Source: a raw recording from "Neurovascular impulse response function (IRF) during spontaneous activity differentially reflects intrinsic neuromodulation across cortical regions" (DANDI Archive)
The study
The authors image spontaneous activity across the dorsal cortex of awake, head-fixed mice, following population neuronal calcium, a neuromodulator sensor and haemoglobin together, while pupil, whisking and body movement track arousal. Other recordings use a mutant control sensor or noradrenergic receptor blockade.

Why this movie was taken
It is one resting-state recording of many, not chosen for what it shows, and may be uneventful. Female Thy1-jRGECO1a mouse Thy1_301, implanted cannula, no stimulus; window over one hemisphere, anterior up (picture may be rotated or mirrored). Left: neuronal calcium (jRGECO1a). Middle: norepinephrine (GRAB-NE). Right: total haemoglobin (blood volume; dilating vessels brighten). All panels show the same field as change from each pixel's clip median, so brighter is more and darker is less, and constant differences are removed. Black surround is outside the exposed cortex. 181 frames, 0.3 s apart, 0-54 s of a 10 min recording; middle and right panels have every other frame interpolated. Smoothed; single cells are not resolved. Fluorescence is corrected for haemoglobin absorption, but vessel artefacts can remain; motion and bleaching are uncorrected. Body movement was highest at about 6-8, 16-18, 26-28 and 52-54 s; pupil stayed at 19-23% of eye diameter. No spatial scale.

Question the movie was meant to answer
How do spontaneous neuronal calcium, norepinephrine and blood volume vary over the cortex and in time, and does the coupling between neuronal activity and haemodynamics depend on neuromodulation?

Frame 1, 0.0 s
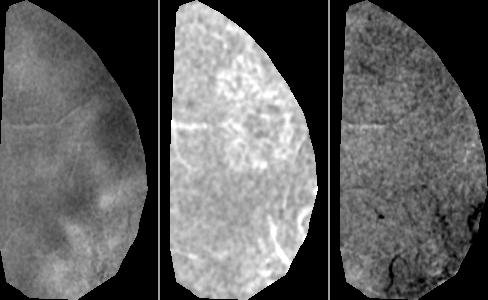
Across the dorsal cortex, Thy1-driven jRGECO1a reports calcium in excitatory, mainly pyramidal neurons, so each patch is summed activity of many cell bodies and their dendrites and axons. Norepinephrine arrives from locus coeruleus axons that branch over the whole cortex, and GRAB-NE senses it outside the cells. From other work, active neurons and astrocytes relax arteriolar smooth muscle, raising blood volume about a second or more later, whereas norepinephrine can constrict vessels. The recording asks whether this neuromodulatory state alters how blood follows neurons.

At the start the mouse is between its strong movement bouts but not still: body movement is somewhat above its usual level, and the pupil is small. Neuronal activity is regional: calcium sits below its clip median in a lateral patch, probably somatosensory cortex, and above it in posterolateral patches, probably visual and neighbouring areas. GRAB-NE is above its median over most of the hemisphere, which could mean a broadly raised norepinephrine tone, though uncorrected bleaching would also make early frames high, and its sharp vessel-shaped lines are probably residual haemoglobin or motion artefact. Haemoglobin is somewhat low frontally and in several posterolateral vessels, consistent with narrower or emptier vessels there. One frame cannot show whether blood is following calcium or norepinephrine.

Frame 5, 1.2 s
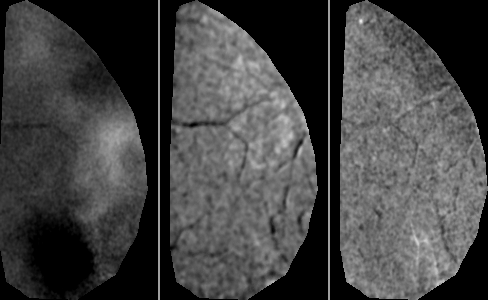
Excitatory populations in neighbouring areas are switching separately, in fractions of a second, between active and quiet states. The lateral, probably somatosensory patch that began low becomes active: calcium peaks focally near its posterior edge at 0.6 s, dips with much of the hemisphere at 0.9 s, then rises again further forward. Posteriorly, probably visual neurons begin active, but a low spot appears there at 0.6 s and is broad and deep by 1.2 s. With the small pupil and no movement bout, this probably reflects synchronous pauses in firing, like the slow-wave activity of low arousal.

GRAB-NE falls almost everywhere, with no matching regional switch. Norepinephrine may be waning, but start-up bleaching would look similar; the fading rings over lateral cortex keep their shape, so probably reflect sensor expression or bleaching. Blood volume rises modestly, including in posterior vessels, about a second after activity there. That fits neurovascular delay or loss of constriction, though vessel lines reversing in the calcium and GRAB-NE signals suggest slight brain movement.

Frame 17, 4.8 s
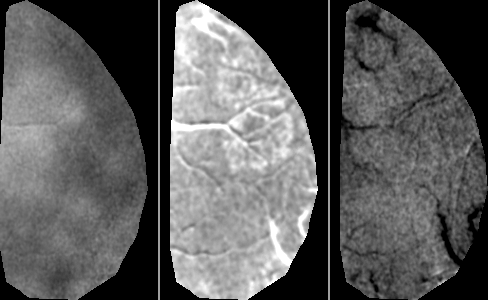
Excitatory populations keep alternating between active and quiet states, and the quiet state now changes place. Visual-area calcium partly recovers at 1.8 s, drops again at 2.4 s and stays focally low to 3.6 s, while frontolateral and posterolateral populations fire at 2.4 s. By 4.2 s lateral and frontal neurons are quiet and posterior ones recover; by 4.8 s medial cortex leads. Such local, offset pauses still fit low arousal, probably through corticocortical and thalamic connections.

GRAB-NE swings up and down, then rises across the hemisphere at 4.8 s with the lateral rings returning, so bleaching cannot alone explain the earlier fall. Norepinephrine may be rising before the first movement bout. Blood volume dips over posterior cortex around 3.6 s, plausibly following the visual pauses by one to two seconds. Its wider fall at 4.8 s could be norepinephrine-driven constriction, but sharp vessels reverse between GRAB-NE and haemoglobin, as at 1.8 s, so motion or incomplete haemoglobin correction probably contributes.

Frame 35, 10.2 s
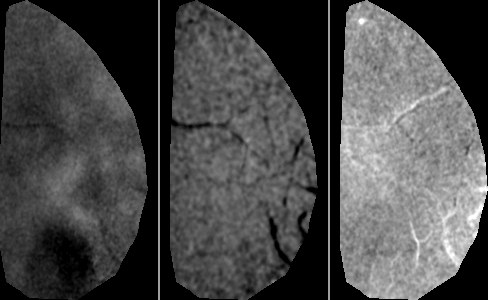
Around the 6-8 s movement bout, cortical excitatory neurons give a focal, sequential burst, and blood follows it locally. After a broad posterior quiet phase at 5.7 s, frontolateral neurons and a small medial patch become active at 6.6 s. The medial patch, probably trunk/hindlimb sensorimotor cortex, peaks at 7.5 s; visual neurons join it and give their largest response of the bout at 8.1 s. A more lateral patch fires at 9.3 s; by 10.2 s calcium is low over most of the hemisphere, deepest in visual cortex.

Medial tissue gains blood from 7.8 s and peaks at 8.4 s, about a second after its calcium, with fine branching vessels filling; by 9.0 s the increase is more diffuse. This suggests arteriolar dilation spreading into the microvasculature. A posterior branch brightens at 9.0 s, about a second after the visual peak.

The large posterolateral vessels, probably veins, do the opposite and lose blood at 7.2-8.4 s. Large draining and meningeal veins also lose blood at locomotion onset in other mice (PMC11931294).

GRAB-NE jumps at 7.2 s and is back near its median by 8.4 s. Noradrenergic axons do fire transiently at movement onset (PMC10238096), but the 4.8 s jump vanished just as fast, so motion or haemoglobin artefact is as likely as release.

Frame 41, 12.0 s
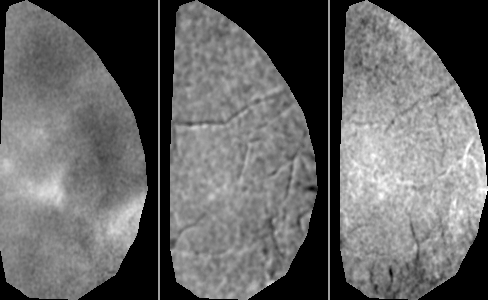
Excitatory populations are rebounding from pauses in sequence, not all at once. Lateral, probably somatosensory, neurons fire strongly at 10.5 s, fade at 10.8 s and are quiet by 11.1 s. Visual-area neurons, deeply quiet until 10.5 s, rebound focally at 10.8-11.1 s and then subside. From 11.4 s a medial patch just in front of visual cortex, probably parietal, and a posterolateral patch, probably auditory or temporal, become active together and persist to 12.0 s. Their shared timing suggests a long-range corticocortical or common thalamic drive, which the movie cannot separate.

Posterior blood volume falls from 10.8 s and clearly by 11.4 s, and a branch that was filled at 10.2 s reverses. This plausibly follows the visual pause by about a second, as dilator drive is lost. Frontal blood also drops by 12.0 s after frontal quiet, while central blood is relatively high.

GRAB-NE rises modestly and diffusely by 12.0 s without matching these patches. Its vessels reverse contrast around 11.4 s, so residual artefact remains likely, and norepinephrine-driven constriction is unproven.

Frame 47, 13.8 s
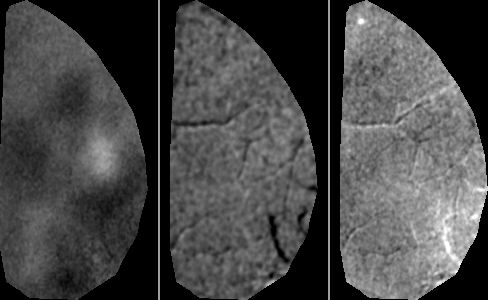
Excitatory populations keep passing activity and silence between areas within fractions of a second. As the parietal and posterolateral patches fade at 12.3 s, a central, probably somatosensory, patch fires alongside a small visual focus, and that visual site is quiet by 12.6 s. At 13.2 s medial sensorimotor neurons pause deeply while frontolateral neurons are active; activity then lies further back along the lateral edge, and a lateral somatosensory patch fires at 13.8 s beside a quiet posterolateral area. This could be a travelling wave or separate thalamocortical events; 0.3 s sampling cannot decide.

Posterior blood volume partly recovers by 12.6 s, plausibly following the visual rebound at 10.8-11.1 s. A wide posterolateral vessel fills steadily from 12.0 to 13.8 s while the mouse is still. Local dilation outlasting the neurons that fired there is possible, but so large a vessel at the edge of the cortex is more probably a vein refilling after it lost blood at 11.4 s.

GRAB-NE darkens along that same vessel, so haemoglobin absorption probably remains there. Its diffuse dip at 13.8 s resembles the brief one at 12.6 s, so waning norepinephrine is unproven.

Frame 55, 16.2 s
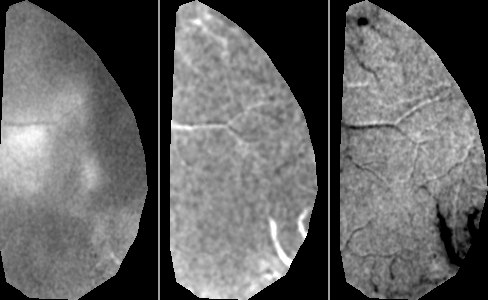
As the second movement bout begins, cortical activity shifts from lateral to medial excitatory populations. Lateral somatosensory neurons, already active at 13.8 s, burst strongly and broadly at 14.1 s, are quiet by 14.4 s and deeply silent again at 15.0-15.3 s, while neurons along their medial border fire. Burst-then-silence suggests recurrent excitation ended by inhibition or adaptation. They partly rebound at 15.6-15.9 s; at 16.2 s the medial, probably trunk/hindlimb sensorimotor, patch dominates, much as in the first bout, so it probably carries movement-related motor or sensory input.

The posterolateral vessels and a frontal spot, full while the mouse was still, lose blood together between 15.6 and 16.2 s. The posterolateral vessels darken across their full width with no bright partner edge, unlike the paired edges on the straight medial vessel. Sideways displacement explains the medial vessel, but venous emptying explains the others better; large surface veins lose blood at locomotion onset in other mice (PMC11931294).

GRAB-NE steps up by about 2% in the same 0.6 s, including between vessels. Locus coeruleus release with arousal is plausible, though less haemoglobin absorption would also brighten the sensor. The lateral burst leaves no clear focal blood increase.

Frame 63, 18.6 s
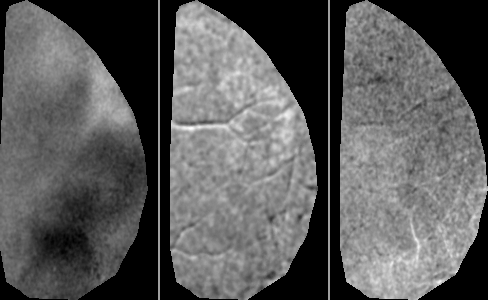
During the second movement bout, excitatory activity passes from medial sensorimotor to visual cortex, and blood volume follows in the same order. The medial patch peaks at 16.5 s with smaller lateral and visual foci. Visual neurons then build to a broad burst at 17.4 s that shrinks toward the posterior edge by 18.3 s. By 18.6 s visual cortex is deeply quiet while frontolateral neurons are active; as with the earlier lateral burst, inhibition or adaptation probably ends it.

Blood rises by nearly 2 uM in medial tissue between 16.2 and 16.8 s, within about 0.6 s of the medial onset, and stays high to 18.0 s. Fine vessels fill across central, lateral and frontal cortex too, so a wider dilation accompanies the local one. Posterior tissue stays low until 17.4 s and fills by 18.0 s, about 0.6 s after the visual peak, with a posterior branch. This repeats the first bout and fits arteriolar dilation; diffuse tissue filling argues against movement of vessel edges alone.

GRAB-NE's rise fades by 16.8 s over frontal and lateral cortex but stays modestly above its median in visual cortex to 18.6 s. The lateral rings darken as central blood peaks, then brighten by 18.6 s. One-way bleaching cannot explain that reversal; residual haemoglobin absorption over patterned sensor expression probably does.

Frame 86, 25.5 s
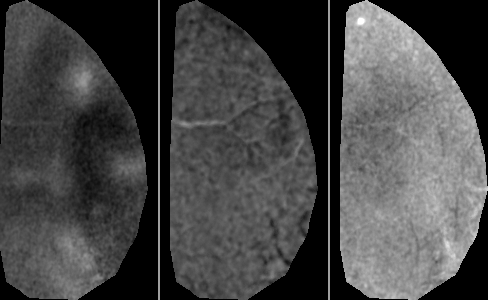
Between movement bouts, in the stillest stretch so far, local neuronal activity continues while GRAB-NE sinks. A lateral focus and visual neurons fire at about 20 s, and visual cortex is deeply silent again at 21.9-22.2 s. Lateral somatosensory neurons, quiet at 21.0-22.2 s, burst abruptly with frontolateral and frontomedial neurons at 22.8 s, the strongest lateral burst so far; a band persists at 23.1 s and subsides by 24.3 s. No medial sensorimotor burst follows. At 25.5 s smaller frontolateral, lateral and visual foci flank a quiet central band.

Haemoglobin rises across the hemisphere by 19.8 s but does not hold, dipping at 20.4 and 22.8 s. About 1.2 s after the lateral burst, at 24.0 s, lateral tissue and fine vessels are fuller than the rest of the hemisphere and medial cortex is lower, consistent with local dilation.

GRAB-NE falls between vessels by 22.2 s, partly recovers, and reaches its lowest level so far at 24.6 s. Low locus coeruleus drive in stillness would fit, though residual haemoglobin absorption could also darken the sensor. Paired vessel edges at 24.3 s indicate displacement, whereas the frontal spot stays full from 22.2 s, more like a vein filled in stillness.

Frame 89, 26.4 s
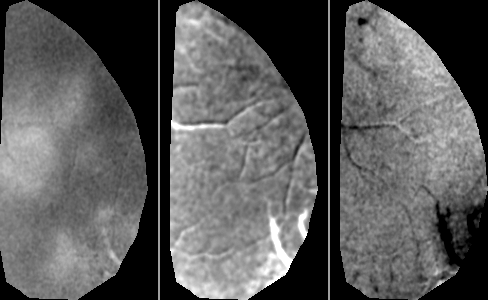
As the third movement bout begins, excitatory activity again moves from lateral to medial cortex. Frontolateral firing broadens at 25.8 s while visual neurons pause. At 26.1 s a broad lateral, probably somatosensory, burst coincides with a frontomedial one, leaving a quiet band between them. By 26.4 s both have faded, and the medial sensorimotor patch dominates, joined by a visual focus. This medial recruitment in all three bouts, and its absence from the preceding still period, strengthens its link to movement-related motor or sensory input.

GRAB-NE rises within 0.6 s, including between vessels and most strongly at the posterior edge. Arousal-linked norepinephrine release is plausible, but haemoglobin falls sharply in the same posterolateral vessels where the sensor signal jumps, so less absorption could lift the sensor signal there. Medial and posterior blood is also low while lateral tissue stays fuller. Norepinephrine-driven constriction would probably develop more slowly. The posterolateral vessels darken across their full width, and the frontal spot reverses with them, exactly as at 16.2 s; this again fits surface veins emptying at movement onset better than sideways displacement.

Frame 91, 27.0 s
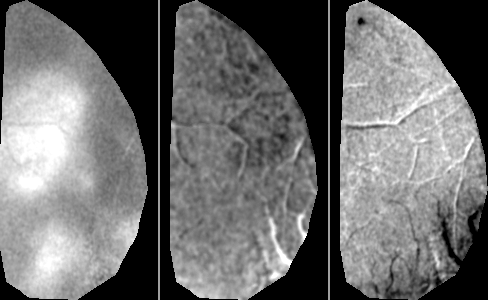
In the third movement bout, excitatory activity strengthens and spreads out from medial sensorimotor cortex. The medial patch sharpens at 26.7 s as visual and posterolateral neurons join and lateral, probably somatosensory, neurons fall quiet. By 27.0 s activity extends forward and laterally, probably into motor cortex, while the visual response narrows to a focus. Movement-related thalamic, motor or sensory feedback could drive this, with horizontal connections spreading it.

Blood volume rises over frontal, lateral and central cortex, and fine vessels fill by 27.0 s. In medial tissue this is about 0.6 s after its neurons became dominant at 26.4 s, the same short delay as in the second bout; laterally it follows the 26.1 s burst by about a second. Both fit dilation driven locally. Paired light and dark edges on the medial vessel show that displacement contributes. Posterior and posterolateral vessels stay low.

GRAB-NE loses its rise within 0.6 s over medial and lateral cortex but remains raised in visual cortex, where blood is still low. The lateral rings darken as blood rises, as in the second bout. Residual absorption therefore shapes the signal strongly, although it does not exclude a brief norepinephrine release at 26.4 s.

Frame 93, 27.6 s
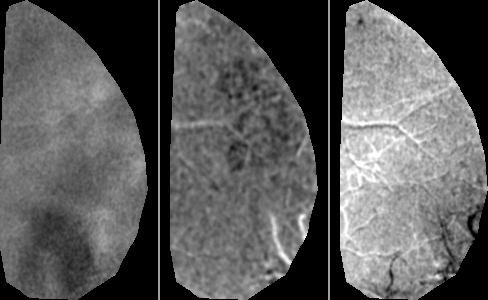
The movement-linked burst now shuts off, and blood fills the medial territory where it occurred. Medial sensorimotor calcium is still clearly raised at 27.3 s, at rather more than half its peak, and falls to near its median by 27.6 s. Visual neurons switch faster, from strong activity at 27.3 s to quiet at 27.6 s, in a horseshoe around the former focus. This repeats the visual burst-then-silence of the second bout, so local inhibition, adaptation or lost thalamic drive probably ends it.

Fine branching vessels over the medial patch fill strongly by 27.6 s, 0.6 s after its calcium peak and 1.2 s after the patch became dominant. The tissue between them fills as well, more than lateral, frontal or visual tissue does, which vessel displacement would not easily produce. A posteromedial branch fills too, plausibly following the visual activity. The place and delay match the earlier bouts and support local arteriolar dilation, with blood outlasting firing. Posterolateral vessels only partly recover.

GRAB-NE shows no renewed diffuse rise. The lateral rings stay dark while a medial vessel reverses, so artefact persists and norepinephrine's contribution remains unresolved.

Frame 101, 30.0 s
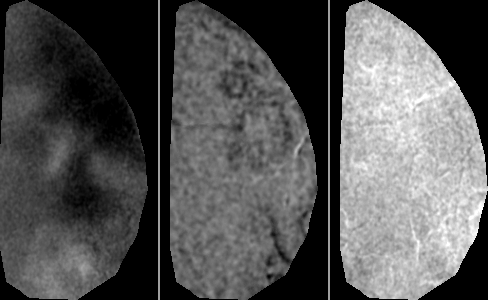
Excitatory populations swing from a lateral burst to lateral silence as the third movement bout ends, and visual cortex rebounds. Frontolateral and lateral, probably somatosensory, neurons fire broadly at 28.5 s; most of the hemisphere falls by 28.8 s. Frontomedial and medial neurons are active at 29.1 s, then a visual focus breaks its silence at 29.7 s. By 30.0 s visual activity is broad and small central foci persist beside deeply quiet lateral cortex, repeating burst-then-silence, probably through inhibition or adaptation.

The medial filling ends quickly, and blood volume drops across the hemisphere to a low at 28.8 s, then climbs everywhere by 30.0 s, frontally first. Tissue between vessels takes part, and no local burst is as wide, so a global influence such as vascular tone or intracranial pressure is superimposed on local dilation; with blood sampled every 0.6 s, breathing-related change cannot be excluded.

GRAB-NE peaks at 28.2 s and is already near its median at 28.8 s when blood is lowest, then dips while blood climbs. Release followed by constriction would give this order, but one such sequence is weak evidence. The rings are bright when blood is low and dark when it is high, so residual absorption still contributes.

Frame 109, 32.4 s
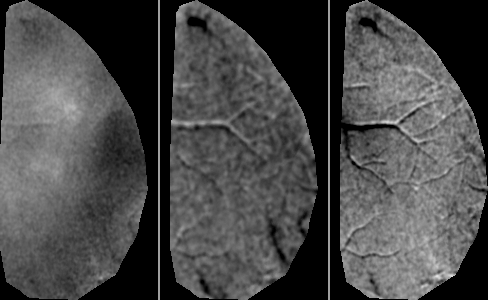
As the mouse starts to move moderately again after a still spell at 30-32 s, excitatory activity relays between areas. Frontomedial and lateral, probably somatosensory, neurons rebound at 30.3 s around a quiet medial patch, and lateral neurons are deeply silent again by 30.6 s. A visual focus fires at 31.2-31.5 s, then two lateral foci at 32.1 s. By 32.4 s the lateral neurons fall silent and activity is broad across medial and central cortex. This lateral-to-medial switch comes as movement returns to about twice its usual level, so it does not weaken the medial link to movement; whether the order reflects movement or an intrinsic corticocortical or thalamocortical sequence is open.

The hemisphere-wide blood rise reverses by 30.6 s, frontally and laterally first, while posterior tissue stays fuller about a second after visual firing, consistent with local dilation. GRAB-NE briefly rises at 31.2 s while blood is near its median, and at 32.4 s the two fall together, so they are not simple mirror images. By 32.4 s paired vessel edges, and a frontal spot dark in both signals, indicate brain displacement, so the vessel tree is not evidence of dilation.

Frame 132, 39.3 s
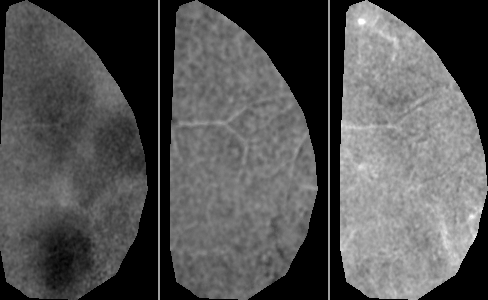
Through a spell of moderate movement, medial sensorimotor cortex fires repeatedly, and blood follows it in a clear spatial match. Medial and visual neurons burst together at 32.7 s. A lateral, probably somatosensory, focus fires at 34.2 s, followed by medial and visual activity at 34.5 s. At 36.0-36.3 s the medial patch alone dominates, nearly as strongly as in the main bouts; a lateral focus and the visual one follow at 36.9 s. Activity lies in medial and probably parietal cortex at 38.1 s, lateral neurons fire again at 39.0 s, and by 39.3 s visual neurons are deeply silent, probably through inhibition, adaptation or lost thalamic drive. Body movement at 32-38 s is about twice its usual level, so these bursts extend the medial link to movement rather than weaken it.

Medial blood rises at 35.4 s and again at 36.6-37.2 s, each within a second of a medial burst, diffusely through the tissue. This supports local dilation better than vessel edges do. The 36.9 s lateral burst leaves no comparable focal rise.

GRAB-NE surges hemisphere-wide at 36.0 s, while frontal blood is low, and is gone by 36.6 s. Brief norepinephrine release with movement is possible, but other jumps as brief coincide with vessel reversals, so residual absorption or motion remains plausible.

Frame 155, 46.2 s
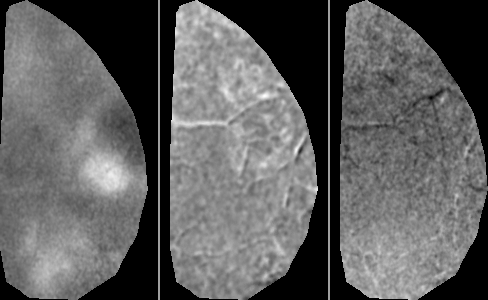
Excitatory populations again trade activity between lateral and posterior cortex, while blood volume swings across the hemisphere. Lateral, probably somatosensory, neurons burst strongly at 39.9 s beside silent visual cortex and are quiet by 40.2 s; at 40.5 s frontolateral neurons fire beside a silent central and lateral band. Visual neurons rebound broadly at 41.7 s with posterolateral ones, then subside. Lateral neurons burst at 43.5 s and are deeply silent at 43.8 s. Medial and visual neurons burst together at 44.7 s; visual ones stay active as frontolateral neurons fire at 45.9 s and a compact lateral patch at 46.2 s. Bursts followed by silence within 0.3 s fit inhibition or adaptation.

Lateral blood rises at 40.8 s, about a second after the 39.9 s burst and more than elsewhere. Posterior tissue and vessels fill at 42.6 s, about a second after the visual burst. Both support local dilation. Blood then falls widely at 43.8 s, rises everywhere at 45.0 s and drops again by 46.2 s, so a wider influence adds to local coupling.

GRAB-NE is high at 43.2 s, just before the blood low, and at 46.2 s, during one, but at 45.0 s both are raised. Neither constriction by norepinephrine nor inverse absorption accounts for all of this, though the bright rings at 43.2-43.8 and 46.2 s show that absorption contributes.

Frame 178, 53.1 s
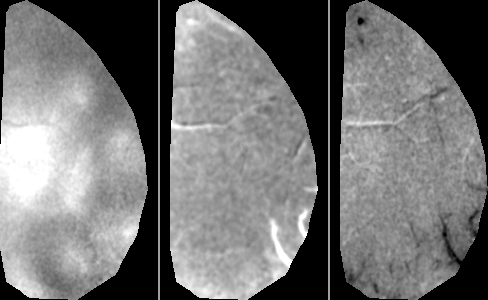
As the fourth movement bout begins, medial sensorimotor neurons fire in the strongest burst of the frames shown. Before it, lateral and frontal neurons fall quiet by 46.8 s, medial ones fire at 47.4 s, and visual neurons are deeply silent at 48.6 s. Frontal and frontomedial neurons fire broadly at 49.2 s, then medial and posterolateral ones at 49.8 s. Visual cortex falls broadly silent at 51.9 s while a lateral, probably somatosensory, focus fires. Visual neurons burst at 52.8 s with the growing medial patch and shrink to a small focus by 53.1 s, when the medial burst dominates with frontal, lateral and posterolateral patches. Movement-related motor or sensory input probably drives this order, as in earlier bouts.

Blood rises widely by 48.6 s, then falls by about 2 uM across the whole hemisphere at 49.2 s, as posterolateral and frontal vessels empty. A fall so wide and fast is not explained by the visual silence. It is too early to judge the response to the medial burst.

GRAB-NE stays raised from 49.2 to 50.4 s, longer than most of its jumps, and rises again by 53.1 s, so norepinephrine release is possible. Opposite vessel signals at 47.4, 49.2-49.8 and 53.1 s mean that venous emptying, displacement or residual absorption contributes.

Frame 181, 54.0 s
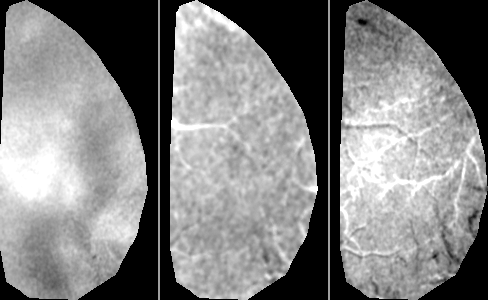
Blood now fills the territory of the medial burst: the clearest local neurovascular response of the movie. Medial sensorimotor neurons peak around 53.1-53.4 s, with lateral and central foci strongest at 53.4 s, then weaken but stay strongly active to 54.0 s. Lateral and posterolateral neurons also remain above their medians, and visual cortex falls from its recent burst to weak activity.

Fine vessels over the medial patch begin filling at 53.4 s and strengthen through 54.0 s, joined by a branching vessel reaching the lateral edge. Medial tissue between vessels gains about 2 uM from 52.8 to 54.0 s, lateral and central tissue less, and frontal tissue stays slightly low. This probably reflects arteriolar dilation, perhaps conducted upstream along vessel walls to feeding branches. A straighter medial vessel shows paired edges, so displacement contributes, but it would not readily raise diffuse tissue blood. A posterior branch fills about a second after the visual burst at 52.8 s, so the spatial match extends there.

GRAB-NE climbs to its highest level since the start and stays there at 53.4-54.0 s, over medial cortex even as blood increases. Simple inverse absorption cannot explain that, and the pupil is slightly wider, so norepinephrine release is more credible here than earlier; it evidently does not prevent local filling.

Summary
Excitatory cortical neurons drive local vessel dilation, probably partly through astrocytes, while locus coeruleus norepinephrine can influence both neurons and vessels. Throughout, neuronal populations traded activity and silence between areas within fractions of a second. Lateral, probably somatosensory, neurons burst and then fell silent (14.1-14.4, 39.9-40.2 and 43.5-43.8 s), as did visual neurons (17.4-18.6 and 27.3-27.6 s), probably through inhibition, adaptation or lost thalamic drive. Medial sensorimotor neurons fired in all four movement bouts (about 7.5, 16.5, 27.0 and 53.1-54.0 s) and during moderate movement (32.7, 34.5 and 36.3 s), but not in the still stretch at 20-26 s; their calcium tracked body movement over the clip (r about 0.8). Blood in medial tissue followed calcium by 0.6-0.9 s, clearest at 8.4, 16.8, 27.6 and 53.4-54.0 s, and visual blood by about a second (18.0 and 42.6 s). Wider blood swings, as at 28.8-30.0 and 49.2 s, exceeded any local burst, and large posterolateral vessels lost blood as movement began. GRAB-NE started high, was lowest around 15 and 24.6 s in stillness, rose briefly at each bout and was sustained only at 53.4-54.0 s. Displacement and residual haemoglobin absorption limit its reading; bleaching alone cannot explain a signal that returns to its early level.

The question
This movie answers partly. It shows that neuronal calcium varies fast and regionally, that blood volume combines local responses lagging by under a second to about a second with hemisphere-wide swings, and that GRAB-NE varies mostly diffusely. Medial coupling holds outside the four bouts too, but is weaker. It does not answer whether coupling depends on neuromodulation. GRAB-NE opposes blood over several seconds and rises with movement, but a mutant sensor blind to norepinephrine does both to a similar degree in another mouse, so neither relation proves release. The pupil stayed small; in a third mouse whose pupil dilated strongly, GRAB-NE rose and stayed up for several seconds, a pattern not seen here. Blood filled locally at 54.0 s with GRAB-NE raised, so any norepinephrine present did not prevent it. In the blockade recording of this mouse the animal barely moved, so its coupling cannot be compared directly. Movement-matched recordings are needed.

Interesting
1. Medial bursts were followed by strong local filling, lateral bursts less reliably: lateral blood rose relative to the hemisphere after 22.8 and 39.9 s, but not after 36.9, 43.5 or 46.2 s. Coupling gain may differ between areas, or medial bursts may simply be larger, longer or joined by movement-related dilation. Confidence is moderate for the difference, low for the cause. Test: fit area-specific response functions to amplitude-matched bursts in motion-corrected data.

2. Lateral firing often preceded medial firing (26.1-26.4, 32.1-32.4, 34.2-34.5 and 51.9-53.1 s), but only with movement: the strong lateral bursts at 22.8 and 39.9 s led to no prompt medial burst. Movement onset may recruit both in sequence rather than one driving the other. Confidence is low to moderate. Test: faster imaging aligned to movement onset, with lateral cortex or thalamus silenced.

3. Large posterolateral vessels and a frontal spot lost blood within 0.6 s of movement, across their full width, while medial tissue filled. Large draining and meningeal veins lose blood at locomotion onset in other mice (PMC11931294), so surface veins may empty as the brain's own vessels expand. Displacement or focus change could contribute. Confidence is moderate. Test: two-photon measurement of vein diameter and flow at movement onset.

